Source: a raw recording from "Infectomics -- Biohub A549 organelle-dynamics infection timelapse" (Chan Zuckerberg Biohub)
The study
Live A549 human lung adenocarcinoma cells carrying a fluorescent organelle reporter and a viral-infection sensor are filmed by light-sheet fluorescence and label-free microscopy, uninfected or infected with a flavivirus. With this marker there are nine uninfected fields (well A2) and nine Zika fields (MOI 5, well B2).

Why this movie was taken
It is one uninfected control field (no virus or vehicle), for comparison with the Zika wells. Top: fluorescence, green = TOMM20 (mitochondria), magenta = mCherry infection sensor. From general knowledge, not the record, such sensors are anchored in the endoplasmic reticulum and move to the nucleus when cut by the viral protease. Bottom: label-free phase of the same field, one plane. 0.186 µm per pixel; 55 frames, 30 min apart, from 3 to 30 h after the other wells were infected. Fluorescence is a projection that may not span the full cell depth, shown at gamma 0.7 with fixed contrast; the brightest parts can saturate. Bleaching, drift and focus are uncorrected. Fields of a well may overlap. The field was not chosen for what it shows.

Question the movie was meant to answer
Without virus, how do the mitochondria, the sensor's brightness and location, and the cells' shape, number and position behave over 27 h?

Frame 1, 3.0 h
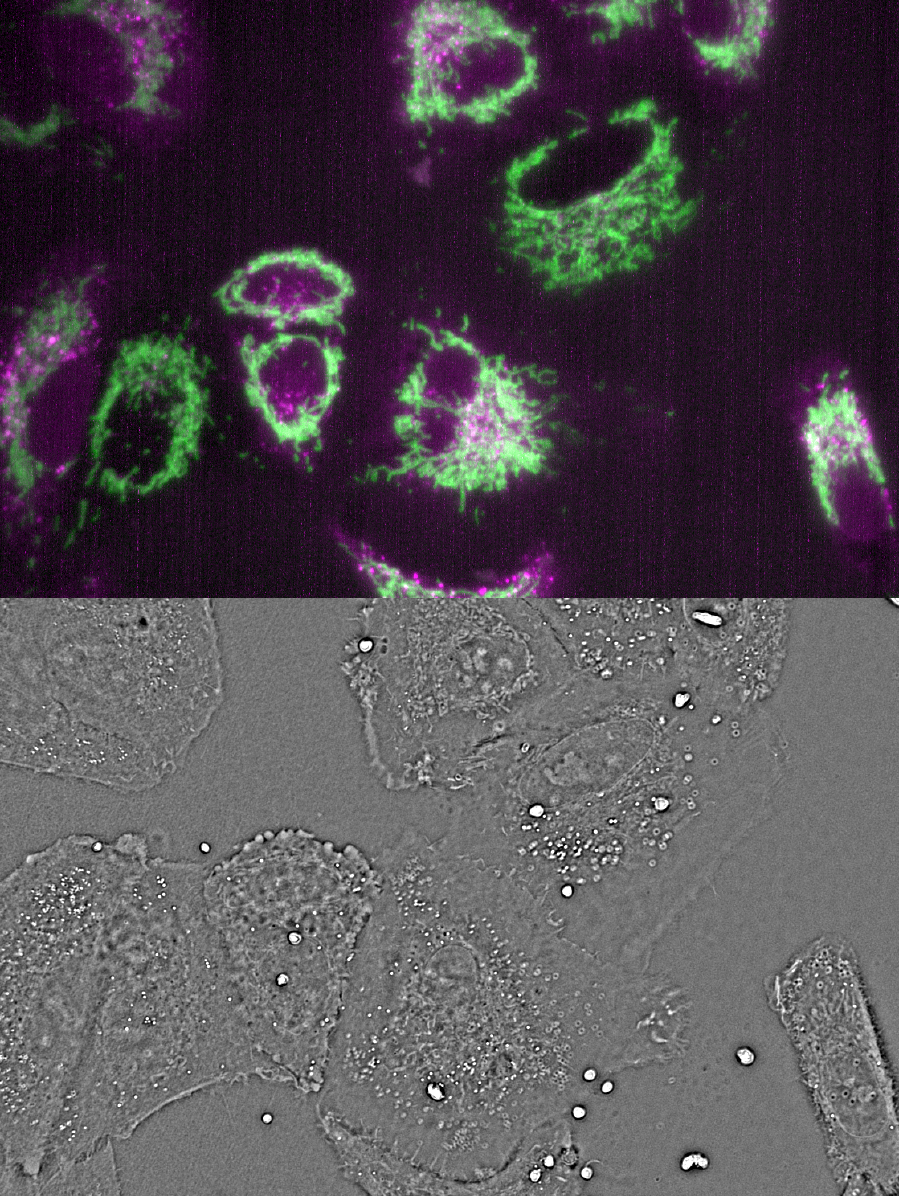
These are A549 lung carcinoma cells, flat epithelial-derived cells that crawl and divide on the substrate, here without virus. TOMM20, part of the import receptor complex on the mitochondrial outer membrane, marks organelles that in cells generally move along microtubules and constantly fuse and divide. The mCherry sensor should stay outside the nucleus unless a viral protease cuts it, so this field tests how steady both signals are without that protease.

The cells are now well spread and subconfluent, with open substrate between them and ruffled or blebby margins on some. Their mitochondria form mostly tubular networks packed around the nuclei, with a few threads and short pieces reaching outward, and there is no widespread fragmentation. Two neighbouring nuclei, each ringed by mitochondria, seem to share one phase outline, so they are probably recent sisters or a binucleate cell. The central cell's network also surrounds two nucleus-sized gaps.

Sensor level varies between cells. Several hold bright puncta near the nucleus, possibly lysosomes, since mCherry resists acid and breakdown, while the large cell with the wide dark nucleus has little. Some nuclear areas carry a faint haze, from either a little nuclear sensor or cytoplasm projected over the nucleus. Weak nuclear signal alone therefore cannot indicate infection.

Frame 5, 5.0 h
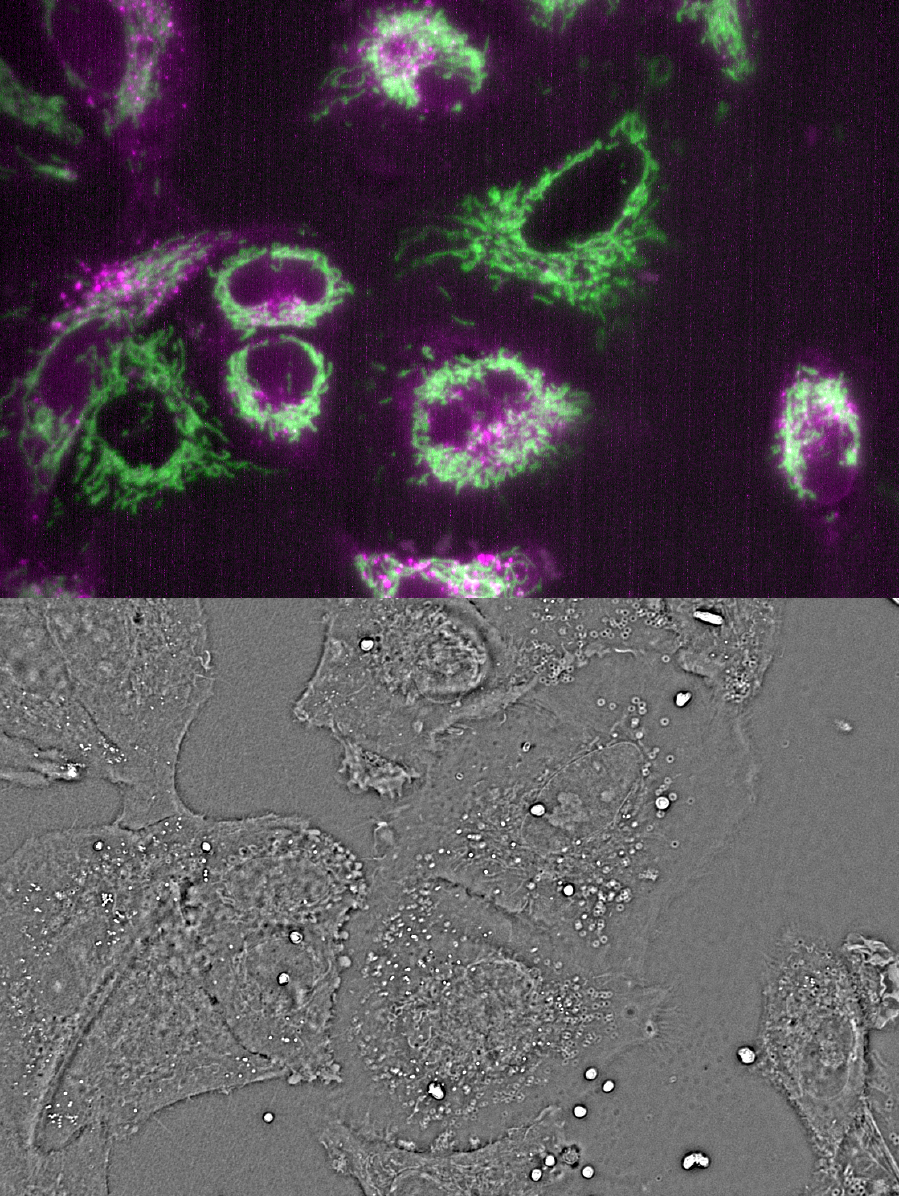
The cells spend these two hours crawling, changing shape and making contacts, and their organelle networks follow. At the upper left, a thin bridge joins a cell to the group below by 4.5 h and broadens by 5.0 h. The isolated cell shifts from narrow to broader, its ruffles moving from end to side, probably as actin-driven protrusion repolarizes. In the far-left cell, mitochondria and sensor stretch into parallel strands along the neighbour's edge. Mitochondria in the wide-nucleus cell shift to one side and send threads outward, probably along microtubules. The central cell's network instead gathers into one ring around both gaps, so these may be one nucleus crossed by organelles rather than two nuclei.

In the paired cells, sensor puncta and short mitochondria overlying the nuclei at 3.0–4.5 h mostly clear by 5.0 h. Much of that signal therefore probably lay above or below the nuclei. The sensor does not accumulate in any nucleus, mitochondria remain largely tubular, and no cell divides or dies.

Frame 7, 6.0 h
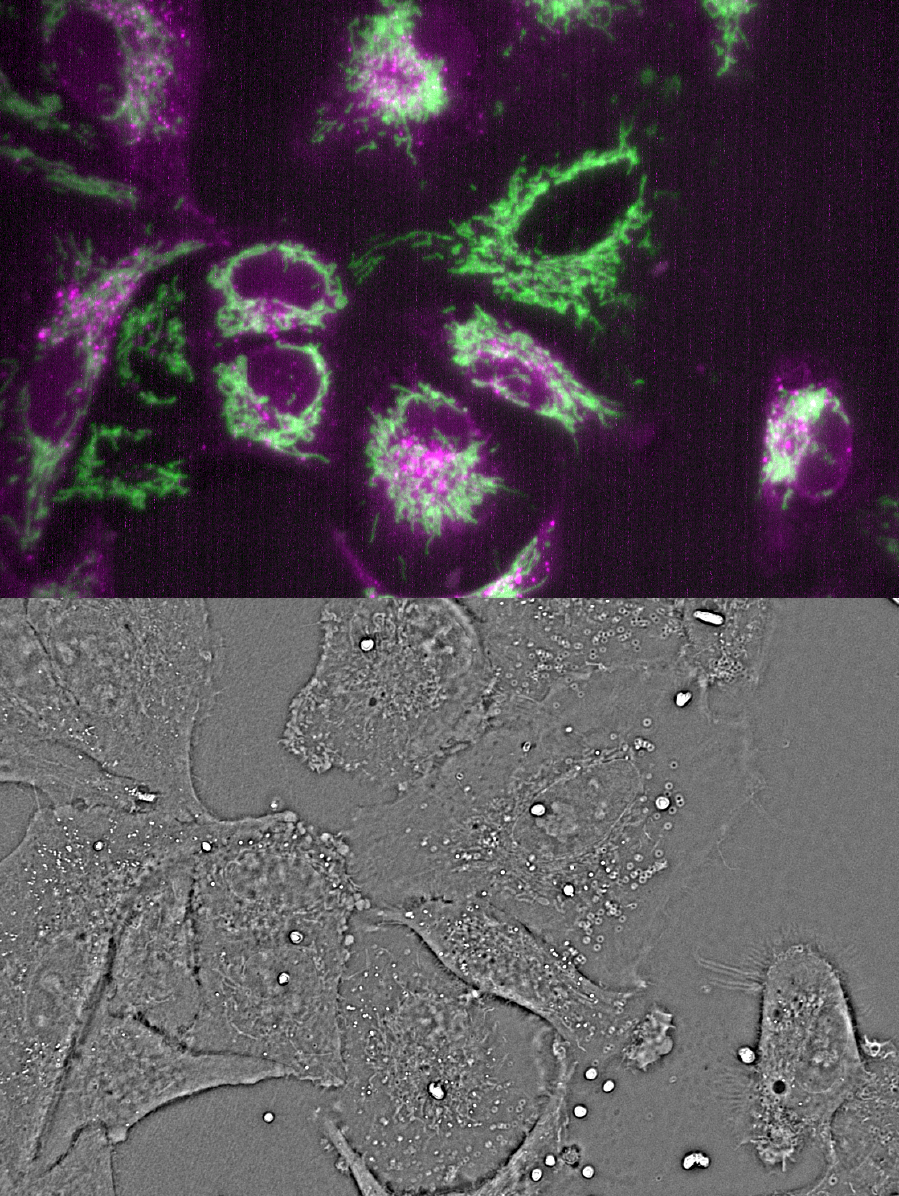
Two cells divide within this hour: the central cell and the low-sensor cell beside the far-left one. Both are rounded at 5.5 h, probably in mitosis, and the central one is still tethered by retraction fibres, its adhesive links to its old footprint. Each is a pair of flattened daughters by 6.0 h, with the lower central daughter respreading over the fibre-covered ground.

During rounding, the central cell's mitochondria become shorter and spread evenly around a dark core. In dividing cells, mitotic kinases activate the fission protein Drp1 and the spindle region excludes large organelles, which probably explains both changes. Both daughters inherit mitochondria, and tubular networks are already back. Sensor puncta enter both central daughters but gather most brightly beside the lower one's nucleus. One nucleus in each daughter favours the single-nucleus reading of the parent.

The wide-nucleus cell extends mitochondrial strands toward the paired cells, which remain paired. No nucleus gains sensor, even through division, so brief mitochondrial fragmentation and rounding occur here without virus.

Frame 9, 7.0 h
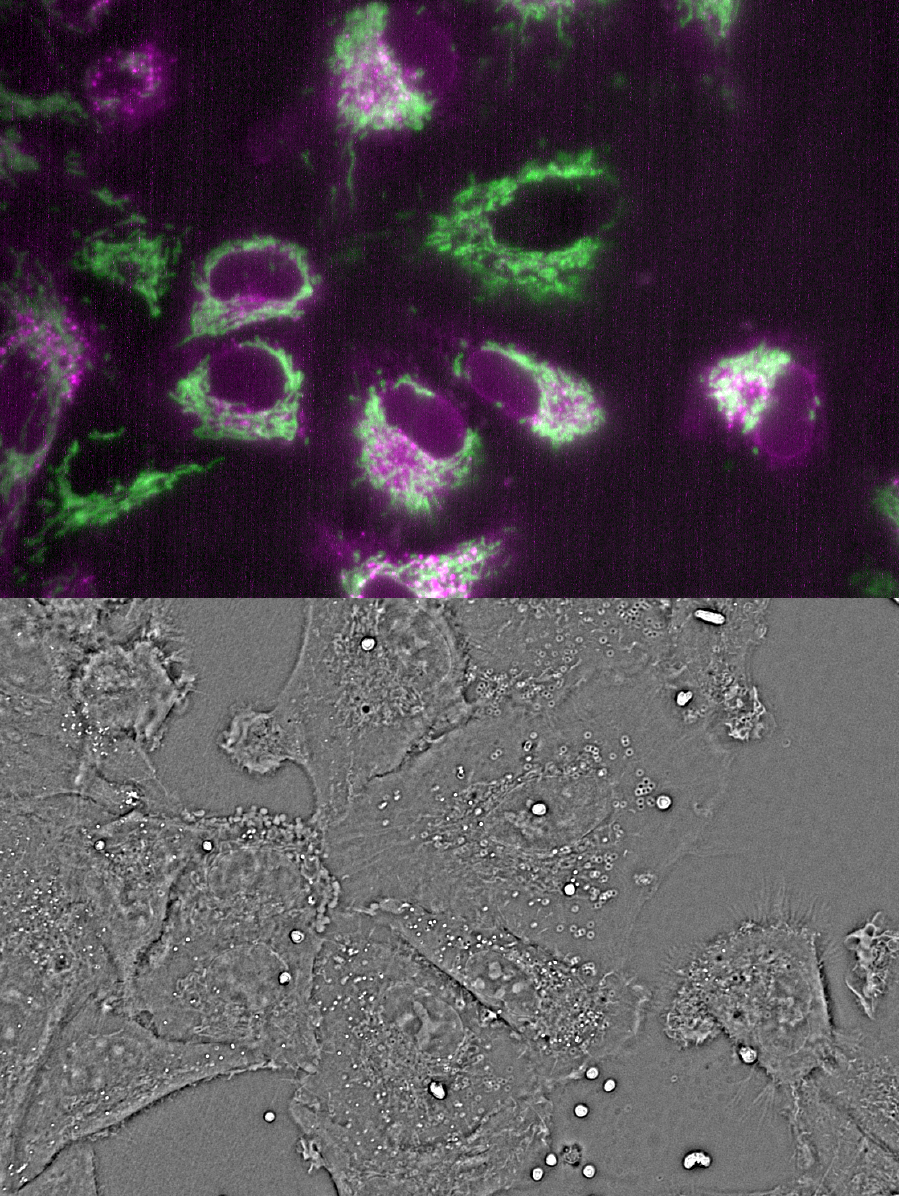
The two new daughter pairs are finishing their exit from mitosis. In the central daughters, mitochondria and sensor puncta that overlay the nuclei at 6.0 h move aside, leaving clear oval nuclei by 7.0 h. In each, the network gathers on the side away from its sister, probably organized by the centrosome and its microtubules. Nucleolus-like bodies are distinct in the upper daughter. The low-sensor sisters move apart, the lower one stretching its mitochondria into strands along a free edge.

The isolated cell's ruffles shift from one end to the other, then to its side, as it broadens; its mitochondria settle on that side, so its polarity is still unstable. The top cell reaches the group below. The broad upper-left cell seems to contract into a compact, ruffled body with a ring of sensor puncta, possibly entering mitosis, though early death is not excluded.

The wide-nucleus cell's long strands largely disappear, through retraction or blur. Nuclear sensor haze remains weaker than the perinuclear puncta, with no clear protease-like relocation.

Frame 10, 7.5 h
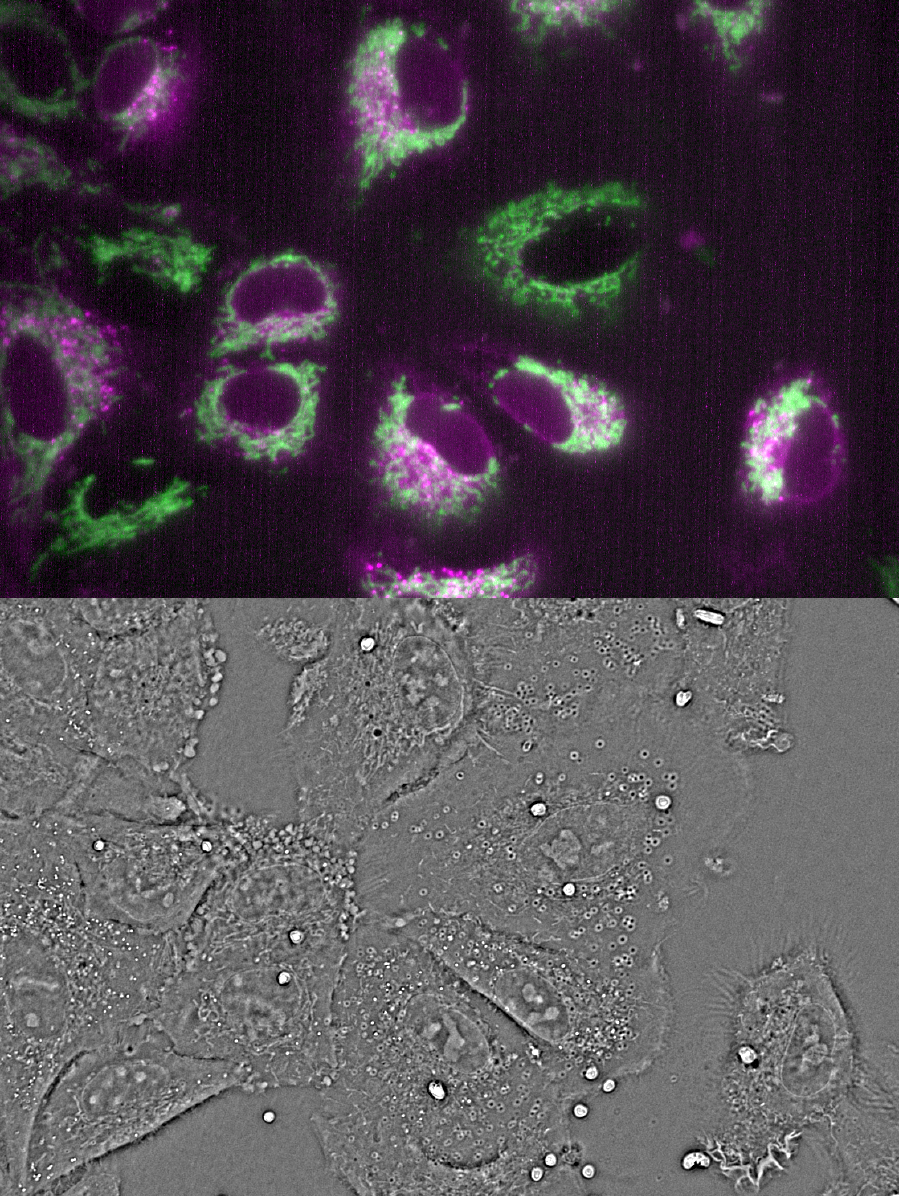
The compact upper-left cell re-spreads with one oval nucleus, its mitochondria and sensor gathered on one side. This makes mitosis or death, suggested at 7.0 h, unlikely; a transient contraction fits better, with blebs still lining its free edge. The whole field shifts together, probably stage drift, so the common displacement is not migration.

The isolated cell narrows and again moves its ruffles, now to the end opposite its longest retraction fibres, while its mitochondria change from a cluster into a crescent along the nucleus. Without neighbours on most sides, its actin-driven front has probably not stabilized. The top cell draws in its ruffled side lobe, and its mitochondria extend further around the nucleus.

The central daughters keep mitochondria on opposite outer sides, and both now show clear nucleoli. Sensor haze fills their nuclei evenly to the rim, suggesting a small genuine nuclear pool. It has not clearly risen since 7.0 h, so without virus this is baseline rather than protease cutting.

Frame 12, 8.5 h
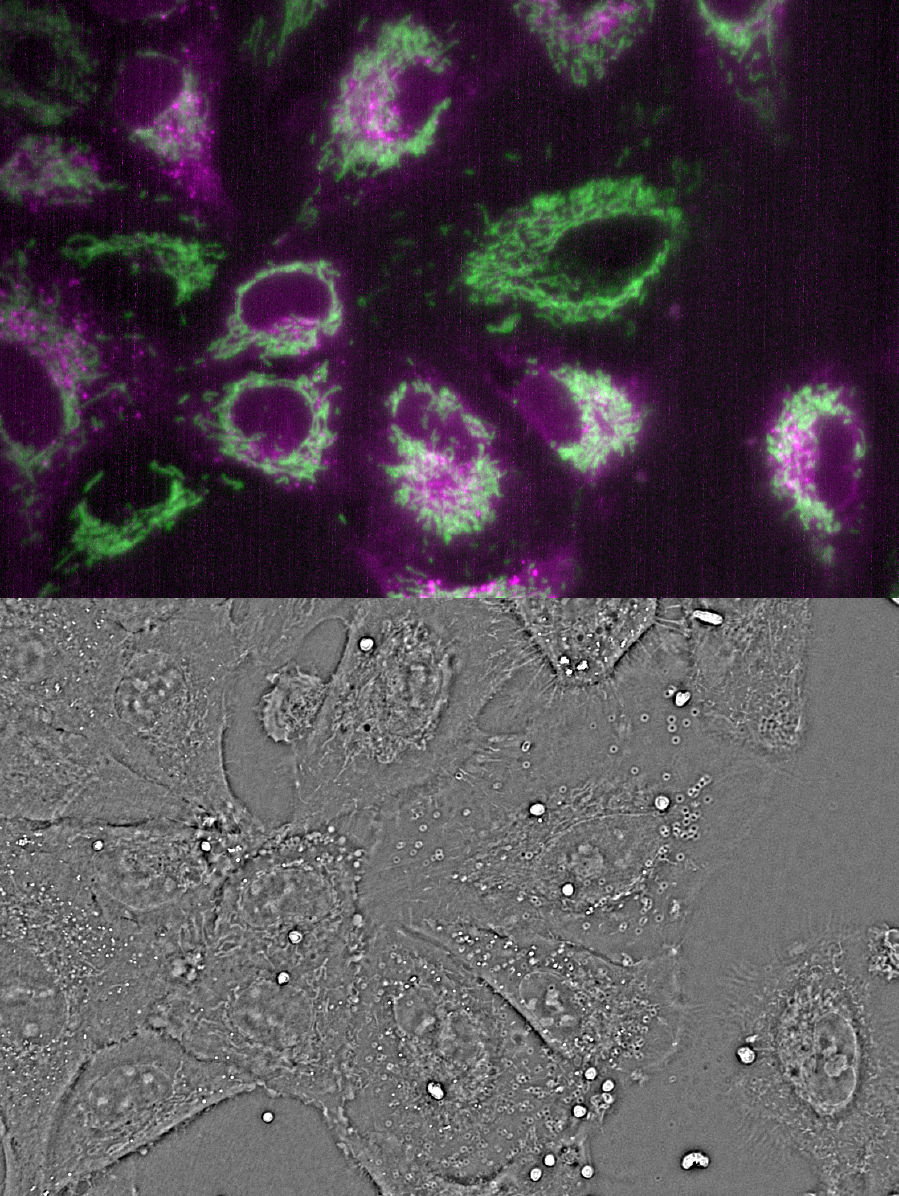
The cells mainly re-spread and reposition organelles this hour. The upper-left cell's blebbed free edge becomes a smooth concave arc by 8.0 h, pulled taut to the group below, suggesting restored cortex–membrane attachment and adhesion. The isolated cell loses its end ruffles by 8.0 h and is broad by 8.5 h, its compact mitochondria opening into a longer arc, so its front has switched again. The upper-right cell does the reverse, contracting by 8.5 h into a sharply bounded body on retraction fibres; this could be a transient contraction or the start of mitosis.

In the lower central daughter, mitochondria radiate around clustered sensor puncta beside the nucleus, probably around the centrosome, as threads cross the nucleus and split its dark area in two. This supports the earlier reading of the parent's "two" nuclei as one overlain by organelles. The wide-nucleus cell gathers a dense tubular network at one nuclear pole, with short mitochondria scattered beyond it; a lower focal plane may also reveal these and the overlying threads.

Sensor haze does not clearly rise in any nucleus, mitochondria stay tubular, and no division is completed and no cell dies.

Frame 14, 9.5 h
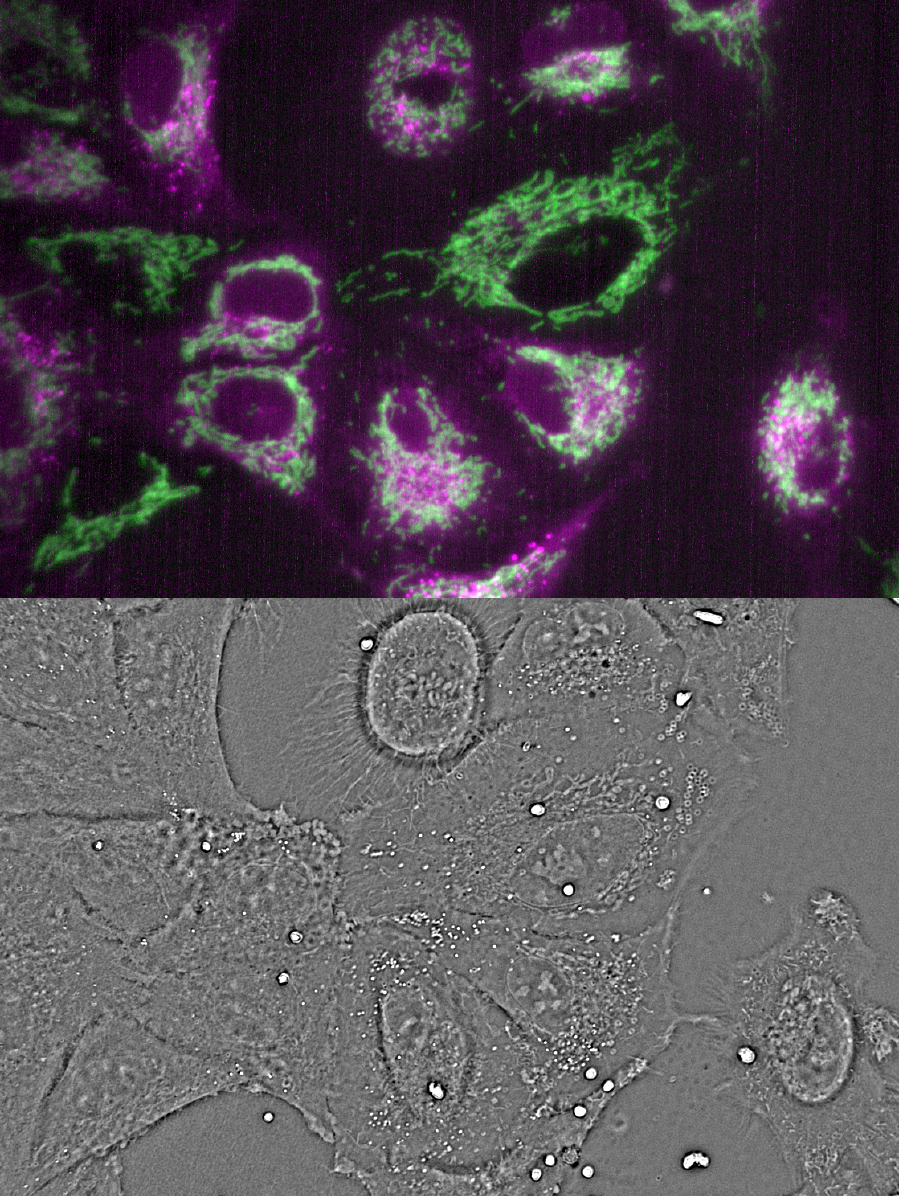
The top cell rounds up between 9.0 and 9.5 h, probably entering mitosis. It is still elongated at 9.0 h, with mitochondrial strands trailing toward the group. By 9.5 h it is a smooth, sharply bounded body ringed by retraction fibres, and its mitochondria are short pieces around a small dark core. This matches the central parent at 5.5 h and again probably reflects Drp1-driven fission, though division is not yet seen.

Its upper-right neighbour does the opposite, spreading over its fibre-covered ground and gathering mitochondria on one side of its nucleus. The wide-nucleus cell again sends long mitochondrial threads toward the paired cells. The bottom cell draws out a tapered, sensor-containing process toward the isolated cell, whose ruffles move from side to end.

In the lower central daughter, the mitochondria–sensor cluster overlies part of the phase-visible nucleus, so "beside the nucleus" was too simple. No interphase nucleus clearly gains sensor.

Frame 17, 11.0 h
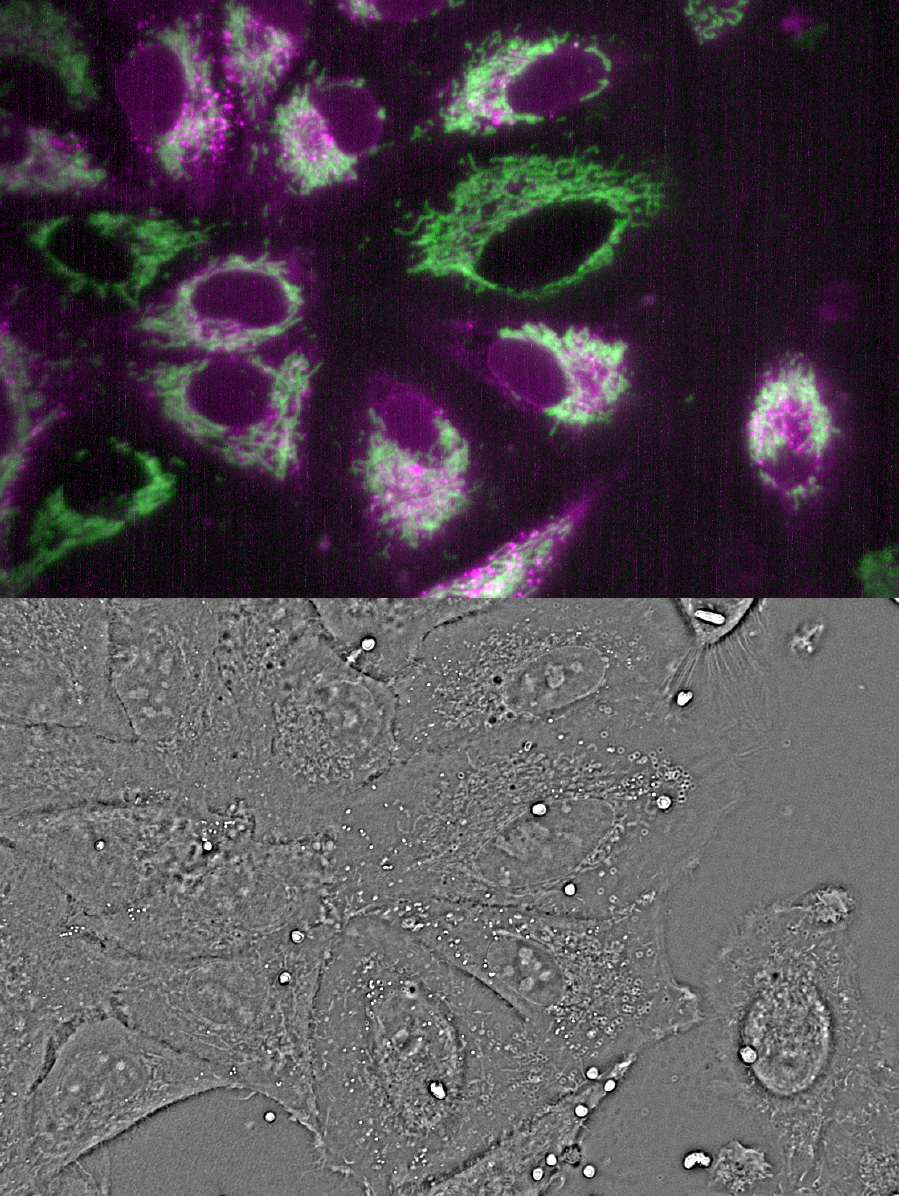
The top cell completes the division suggested at 9.5 h: by 10.0 h it is two daughters, so its rounding and short mitochondria were mitotic. The lower daughter moves into the open gap and flattens, while a neighbour from outside the field extends a ruffled edge into it. Together they close the gap by about 10.5 h, probably by actin-driven spreading until contact. The daughter's mitochondria and sensor first surround its nucleus, then gather on one side, as in the earlier daughters. From the neighbour, mitochondria, sensor puncta and dark vesicles follow into the field by 11.0 h, its nucleus still out of view.

The upper-right edge cell withdraws between 10.5 and 11.0 h, leaving retraction fibres and short mitochondria, possibly entering mitosis. The wide-nucleus cell again loses its long strands, keeping a dense tubular network on one side of its nucleus.

Sensor haze is easier to see in several nuclei by 11.0 h as organelles move off them, but above background it does not rise: it is level or slightly lower in the central daughters and the new daughter. Nuclear sensor is therefore holding at baseline rather than being released by protease cutting.

